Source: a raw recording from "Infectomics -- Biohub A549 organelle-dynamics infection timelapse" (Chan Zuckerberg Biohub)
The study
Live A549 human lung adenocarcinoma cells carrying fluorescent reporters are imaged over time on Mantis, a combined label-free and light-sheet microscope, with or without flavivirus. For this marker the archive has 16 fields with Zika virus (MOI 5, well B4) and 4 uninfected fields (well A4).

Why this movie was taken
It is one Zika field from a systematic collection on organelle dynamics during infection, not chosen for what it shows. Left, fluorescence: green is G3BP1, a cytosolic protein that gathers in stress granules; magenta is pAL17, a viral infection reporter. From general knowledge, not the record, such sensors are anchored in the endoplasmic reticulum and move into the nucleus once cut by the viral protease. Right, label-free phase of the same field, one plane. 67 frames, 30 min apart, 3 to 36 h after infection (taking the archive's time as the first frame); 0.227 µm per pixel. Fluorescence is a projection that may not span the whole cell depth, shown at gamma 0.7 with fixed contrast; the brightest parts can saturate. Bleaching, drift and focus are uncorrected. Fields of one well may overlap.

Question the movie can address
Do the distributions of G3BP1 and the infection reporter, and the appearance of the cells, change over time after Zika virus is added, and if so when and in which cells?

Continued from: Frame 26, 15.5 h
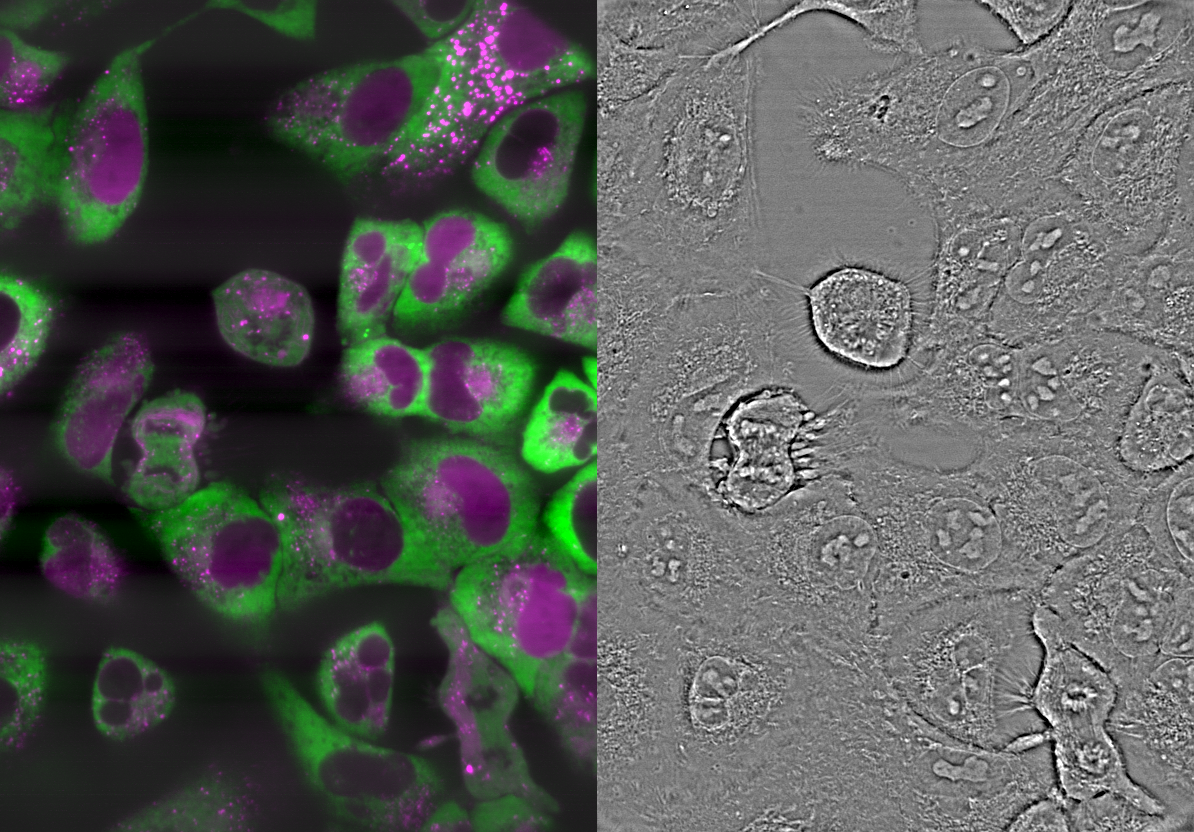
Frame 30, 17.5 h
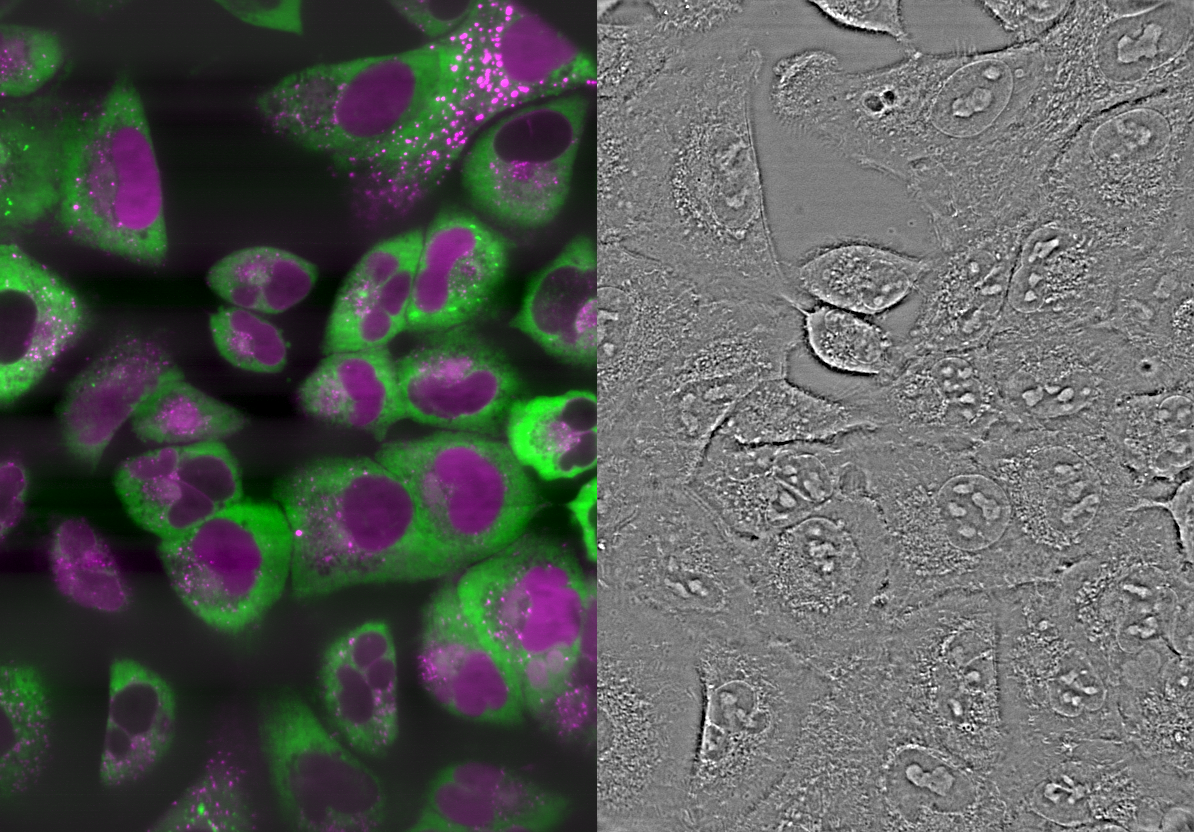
Nuclear pAL17 is now clearly raised in several host cells, yet three other host cells finish division, so neither infection nor its reporter has stopped the sheet from dividing at 17.5 h. The large right-hand nucleus carries about half as much again as at 10.5 h, the lower-right one more than twice as much, and the previously dim nucleus between the large cells has begun to rise. About a sixth of nuclear regions now hold well over the pAL17 of their surrounding cytoplasm; none do in the uninfected fields at this time. Viral protease release of the reporter is the likeliest cause.

The left-central cell has split by 16.0 h and its daughters flatten. Both hold pAL17 puncta, compact in the upper and spread among nuclear lobes in the lower, so the unequal inheritance I suggested looks only partial. The rounded bilobed cell blebs at 16.5 h, as expected of strong cortical contraction, and is a pair by 17.0 h, confirming mitosis. The waisted lower-right cell yields two spread cells with ordinary nuclei by 16.0 h.

In one recent daughter, the nuclear hollow and its pAL17 patch swing together from the side to the top, as centrosome-linked membranes would.

Small G3BP1 puncta become clearer in a few cells: near the nucleus of one upper daughter, across its neighbour by 17.5 h, and at the left edge from 16.5 h. That neighbour is among the earliest pAL17 importers, so a response to infection is possible, but most G3BP1 stays diffuse.

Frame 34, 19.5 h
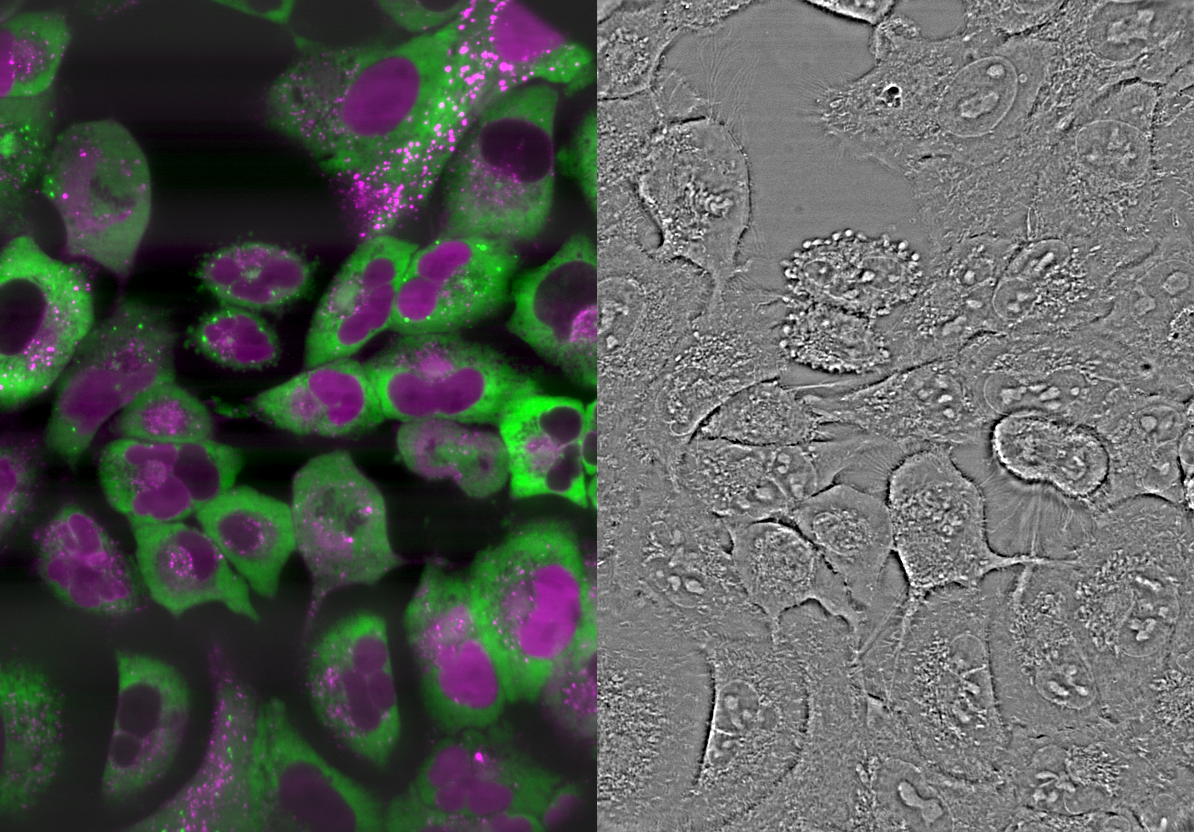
PAL17 import spreads, yet cells that already carry it still enter mitosis. The large right-hand cell, one of the early importers, breaks down its nuclear envelope at 18.5 h and segregates chromosomes by 19.5 h; the upper-left cell, also raised in pAL17, is mitotic from 19.0 h. Their released nuclear reporter mixes into the cytoplasm, which turns paler. The lower-left cell loses its nucleus by 18.5 h, cleaves at 19.0 h and yields two cells by 19.5 h, and the large cell's neighbour has also entered mitosis. Protease activity, if that is what pAL17 reports, therefore does not block division here. About a third of the interphase nuclear regions now hold well over their surrounding pAL17.

The two small sister cells beside the central gap bleb persistently. From 18.0 h small G3BP1-containing blebs cover both and still cover them at 19.5 h. Their nuclear outlines remain intact, so this is not mitotic blebbing. Cortical contraction is likely; early death lacks support from chromatin collapse, and blebbing cells also occur in uninfected fields, so a viral cause need not be invoked. G3BP1 also forms a spot in the upper cell's nuclear hollow, then fades; this could be pericentrosomal accumulation.

The right-hand upper daughter, strongly positive for nuclear pAL17, gains sparse round G3BP1 puncta. Most G3BP1 stays diffuse, so stress granules remain unproven.

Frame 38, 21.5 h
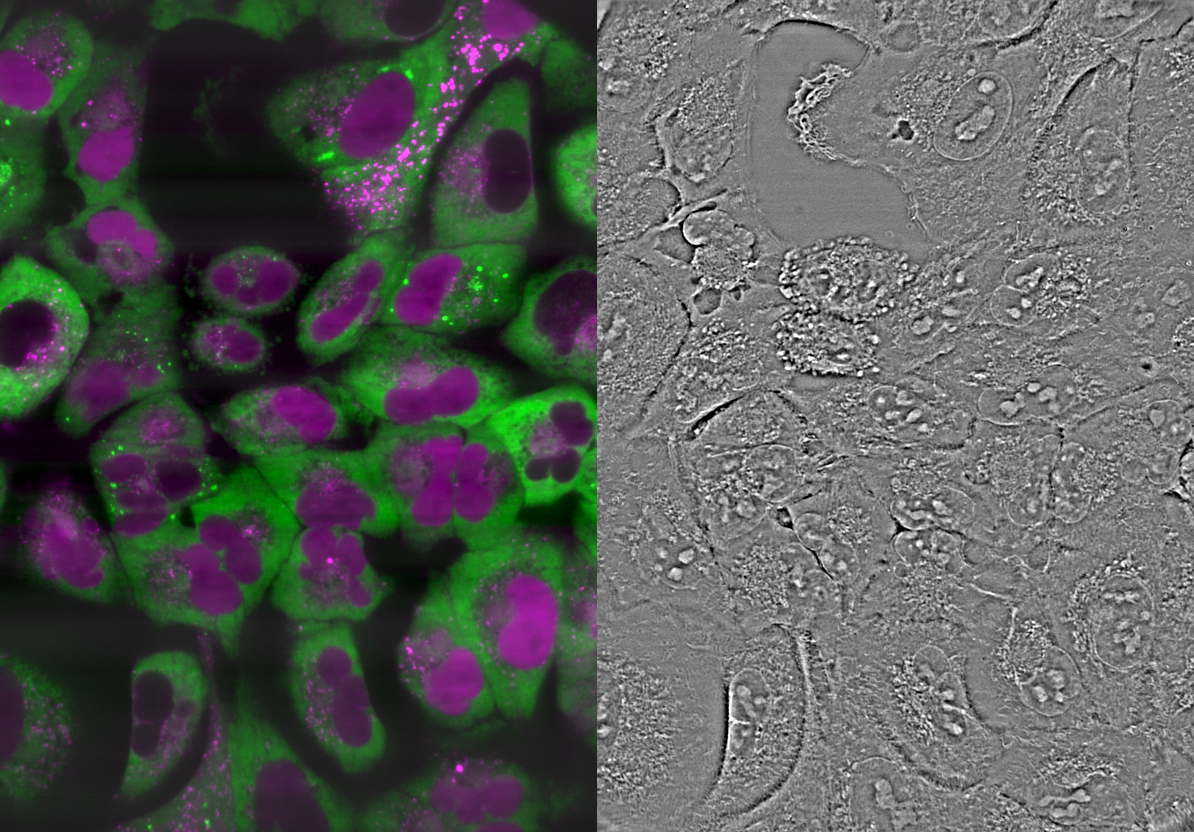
Mitotic exit and a G3BP1 response now run side by side, in cells that already import pAL17. The right-hand large cell and the upper-left cell have each become two daughters by 20.0 h. The third mitotic cell is hourglass-shaped then, and split by 20.5 h. As the daughters spread and seal the gaps between them, pAL17 returns to their nuclei, lobed in several, within 30 to 60 minutes. Re-import of the pool released at envelope breakdown explains the speed; in the daughters of the large and upper-left cells, that pool was already raised before division. In the left daughter of the large cell, and the lower one of the upper-left pair, the nucleus now lies against a round hazy patch, a possible replication compartment.

In the right-hand upper daughter, G3BP1 puncta multiply and cluster beside the nucleus by 21.5 h while its sister stays mostly diffuse. Persistence makes genuine condensates more likely, probably a local stress response, though G3BP1 alone cannot prove it. This cell's nuclear pAL17 is now about three times its surroundings, so the puncta are not confined to uninfected bystanders. The left-central cell gains peripheral puncta too.

The bright G3BP1 cell and its upper neighbour show small G3BP1-free vacuoles more clearly. The bright cell's nuclei remain low in pAL17, so endosomal swelling fits better than Zika. The two small cells keep blebbing with intact nuclei, which argues against rapid apoptosis.

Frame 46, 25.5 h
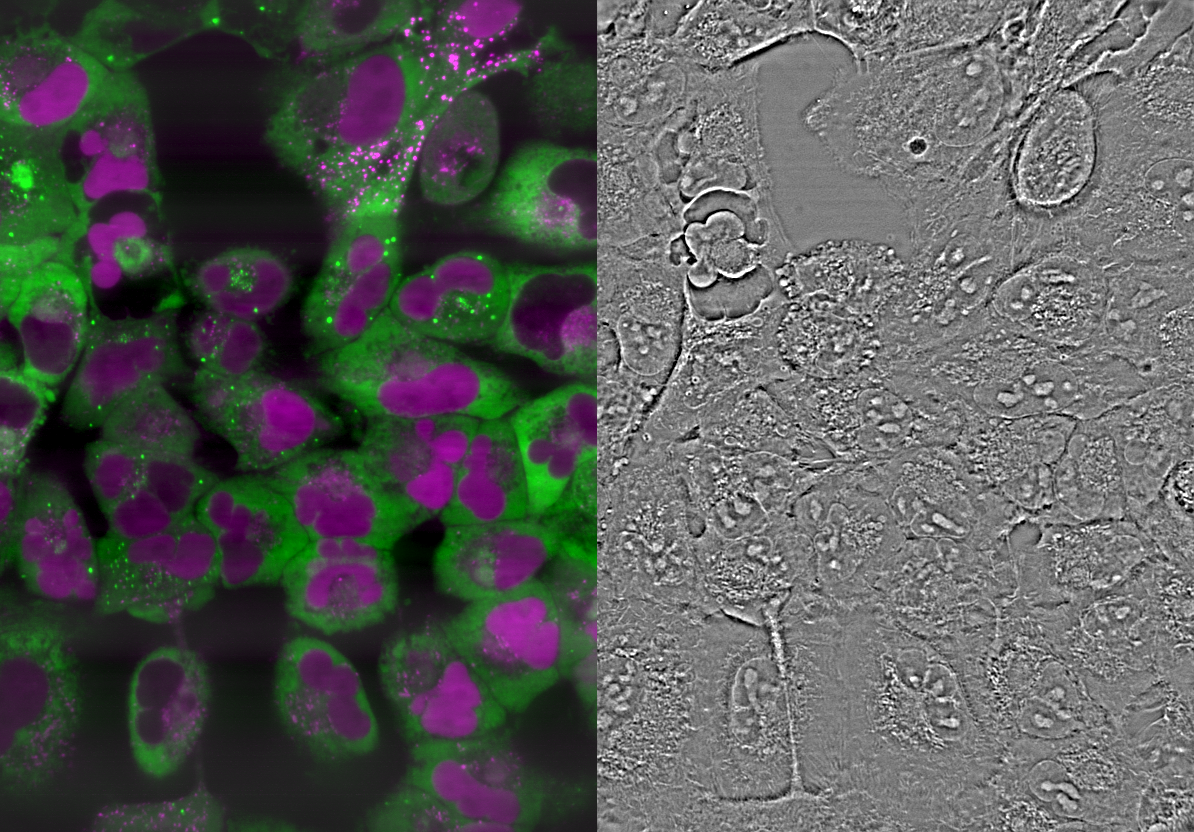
The clearest candidates for virus-linked damage are two sister cells left of the open gap, daughters of the upper-left cell that carried raised nuclear pAL17 before it divided. In the lower sister, small G3BP1-free spaces beside the nucleus at 22.0 h become a large vacuole by 23.0 h. By 25.5 h vacuoles on both sides squeeze its strongly pAL17-positive nucleus into lobes around a round, G3BP1-containing inclusion. The upper sister has smaller vacuoles, a detached round nuclear lobe and a fainter inclusion. In other work Zika swells ER-derived vacuoles in a paraptosis-like death; blocked endosomal traffic could look similar. Compression could add to the nuclear signal, but the parent's earlier rise makes protease cleavage likely. Across the field, about half of the nuclear regions now hold well over their surrounding pAL17, against none in uninfected fields.

Infected-looking cells still divide. The lower-right cell, the strongest early importer, loses its nuclear envelope at 23.0 h, is two cells by 24.5 h and refills the lower daughter's nucleus brightly by 25.0 h. The upper daughter has a small round inclusion beside its nucleus. The bright left-edge cell rounds at 22.0 h and is two by 23.0 h; an upper-right cell has rounded at 25.5 h, probably entering mitosis.

G3BP1 puncta persist in the upper blebbing cell's nuclear hollow and appear in more cells, well above anything in uninfected fields. Condensates are plausible, vesicles not excluded.

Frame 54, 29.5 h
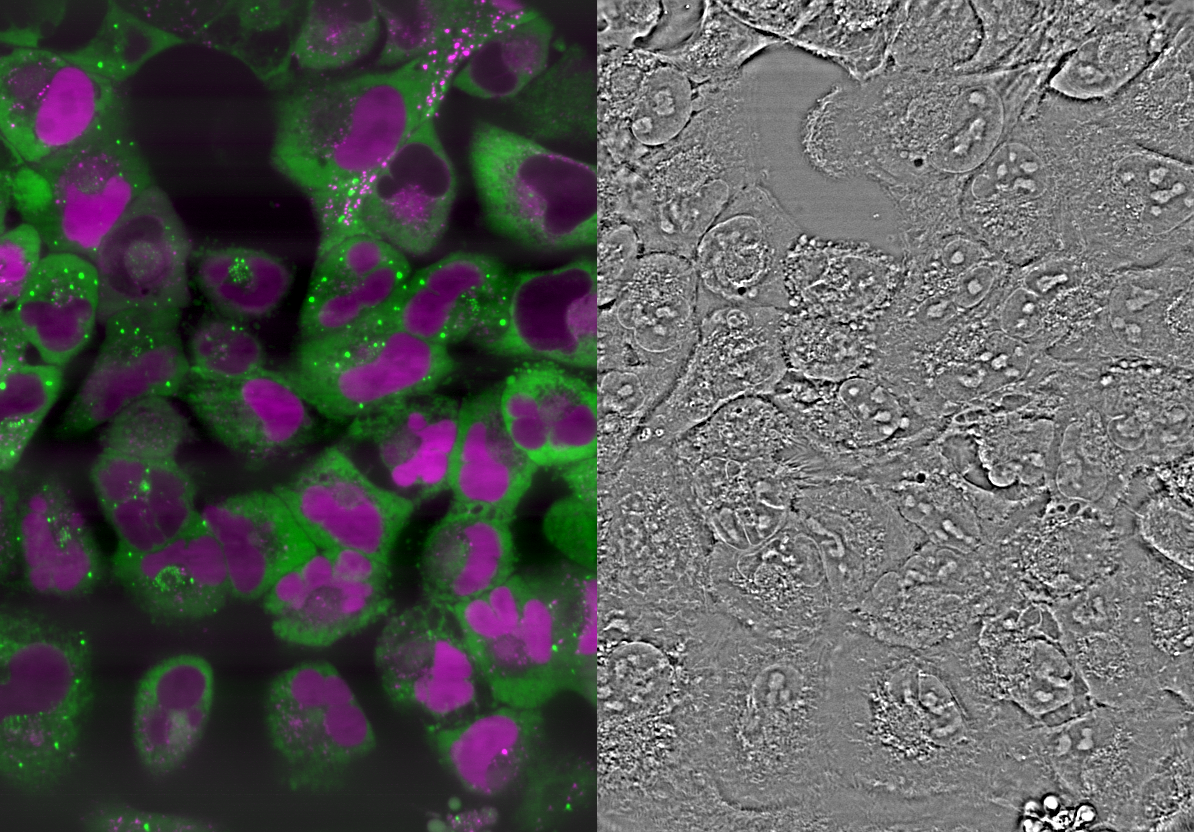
The giant vacuoles collapse quickly, but the swollen sisters by the gap do not simply recover. Both stay vacuolated to 28.5 h and lose the large spaces by 29.0 h, flattening as they do, so the swelling itself is reversible. Then, between 29.0 and 29.5 h, the lower sister's nucleus abruptly loses most of its pAL17 while its cytoplasm gains a haze of it, and the round inclusion loses its G3BP1 brightness. The cell neither rounds nor divides, and a ring-shaped nuclear outline remains. A leak through a ruptured or failing nuclear envelope fits this sudden exchange better than spreading or thickness; the earlier squeezing could have weakened the envelope. The upper sister keeps its strong nuclear pAL17.

Death appears elsewhere: a cell at the left edge breaks into coarse blebs at 26.0 to 26.5 h, and round bodies carrying G3BP1 and pAL17 drift in at the lower right by 28.5 h, probably remains of a dying cell.

G3BP1 puncta become more numerous in the right-hand upper daughter and in the broad cell below, especially from 28.0 h. A perinuclear cluster also appears in a lower-left cell. This slow, cell-by-cell spread suggests chronic stress or vesicle accumulation; most G3BP1 remains diffuse.

The rounded upper-right cell yields two daughters by 27.0 h, which spread with dim pAL17 nuclei. Right of centre, a cell retracts around a lobed nucleus that was already rich in pAL17, and below it a daughter of the lower-right cell bends its nucleus into a crescent round its growing inclusion by 28.5 h.

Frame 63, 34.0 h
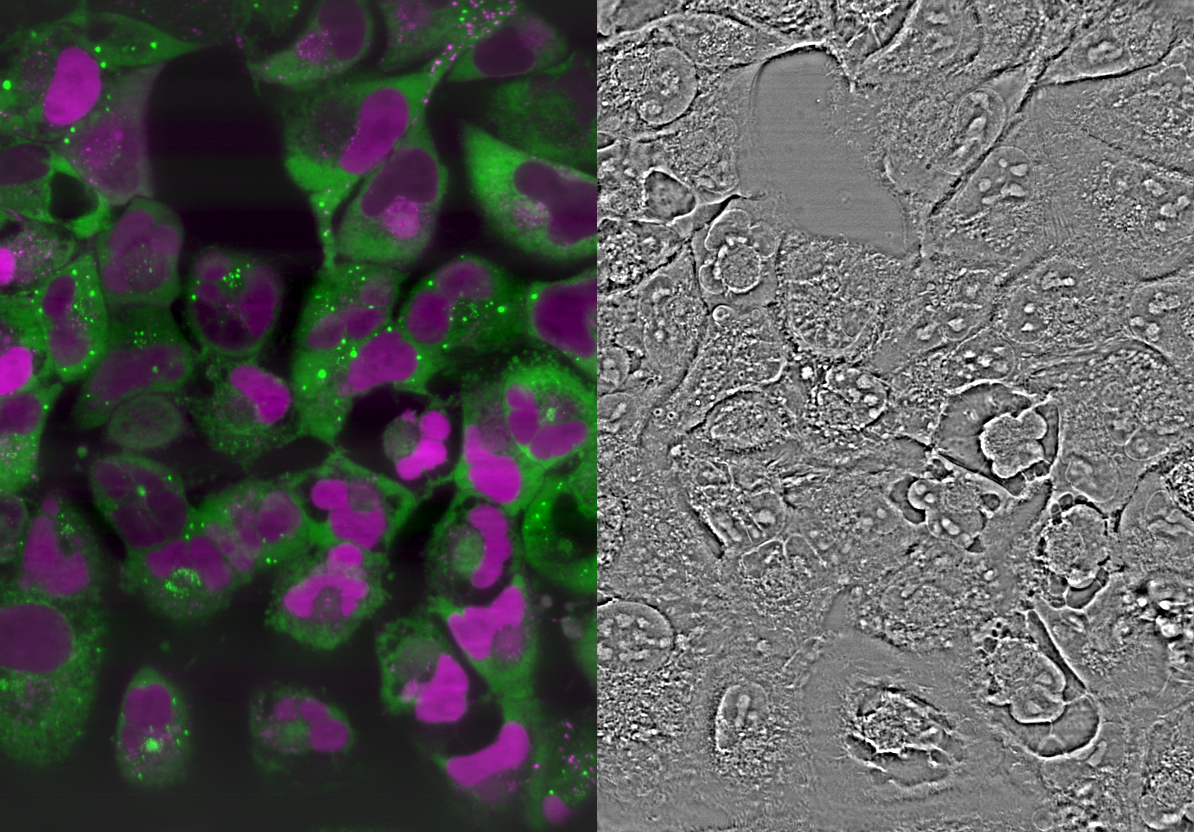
A group of host cells right of centre and below now offers this movie's best candidates for productive Zika infection, and it descends from the two cells that imported pAL17 first. At 31.0 h two nuclei curve around a smooth round inclusion carrying G3BP1 and weak pAL17 signal; a third, lobed nucleus presses against a similar body. Several of these cells retract from their neighbours, lose cytoplasmic G3BP1 intensity and become foamy with peripheral vacuoles, while pAL17 stays strongly nuclear. In other studies flaviviruses gather ER into perinuclear replication compartments [PMC10754076] and G3BP1 colocalises with Zika double-stranded RNA [PMC6613768], so replication factories are plausible. Compaction may now add to the nuclear signal, but the rise long preceded it.

These cells show few G3BP1 puncta, whereas puncta persist in the upper daughters. The right-hand one also imported pAL17 early and strongly and has since dimmed, so weak signal now does not mark it as uninfected. Viral suppression of stress granules could still explain the most compact cells, but differences in stage or condition could too.

The upper small cell stops blebbing and spreads, and by 32.0 h one larger, lobed nuclear region replaces the sister pair's two nuclei: fusion or overlap is possible. Between 33.5 and 34.0 h the upper of the formerly vacuolated sisters suddenly loses nuclear pAL17 to its cytoplasm without rounding, as its sister did earlier. Envelope rupture is likelier than mitosis.

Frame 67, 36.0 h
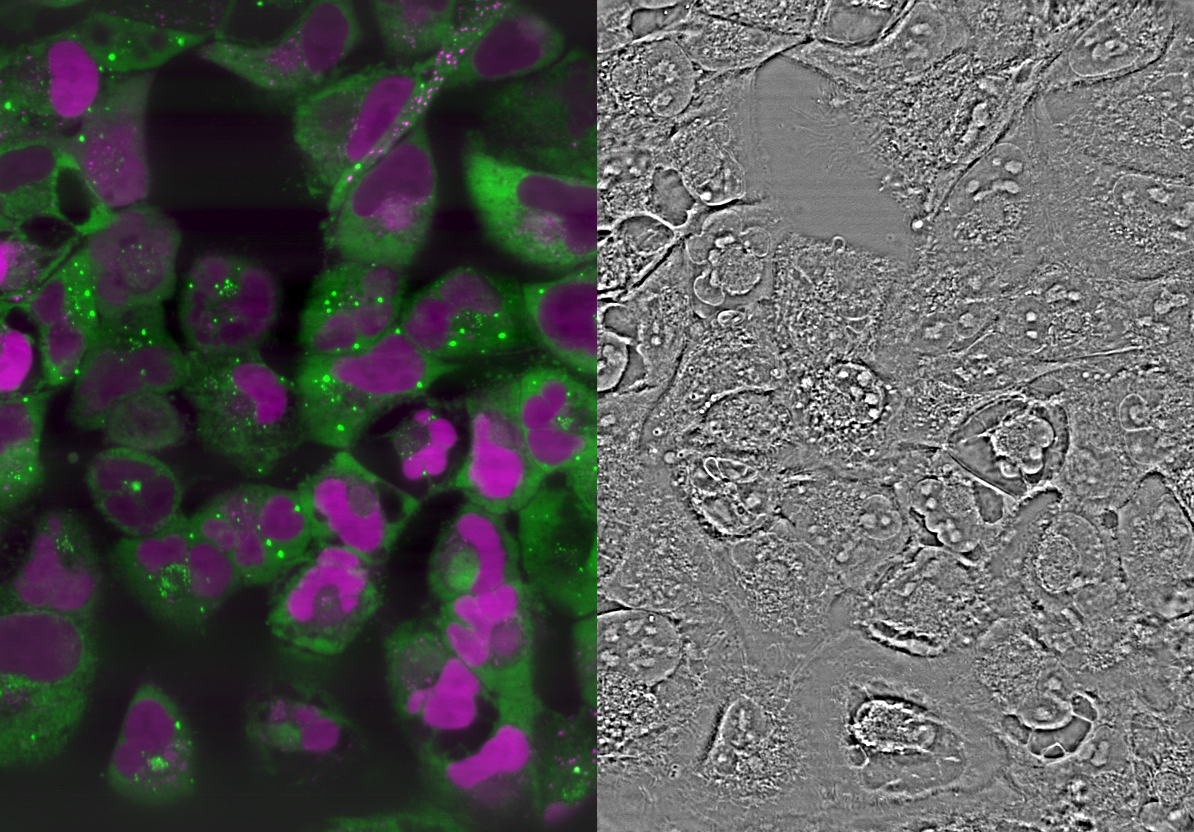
The candidate infected cells do not collapse together: some keep remodelling while others deteriorate. The right-hand crescent nucleus still wraps its round G3BP1-containing inclusion, but by 35.0 h its cell has relaxed against its neighbours and lost its coarse phase vacuoles, so this vacuolation too can reverse. The cell below it becomes compactly lobed by 35.0 h. In the isolated compact cell the inclusion loses G3BP1 signal as the surrounding space narrows, and the lowest foamy cell dims and shrinks, possibly dying. Strong nuclear pAL17 with inclusions still fits viral protease and replication factories, though neither is proved.

The upper-left cell keeps pAL17 spread through its cytoplasm without rounding or dividing, favouring envelope rupture over mitosis. Both vacuolated sisters have now leaked nuclear reporter in this way, so weak nuclear pAL17 no longer means absence of infection in every cell.

G3BP1 puncta persist for hours in the upper daughters, more like chronic condensates or vesicles than an acute stress-granule wave. Near the top, a thin process carrying pAL17 puncta slides between neighbours, so motility continues. In two uninfected fields followed to the same time, nuclei stay dim, G3BP1 puncta do not accumulate and no comparable giant vacuoles were seen, while cells still divide and bleb. Uneven infection is therefore the likeliest explanation for these changes.

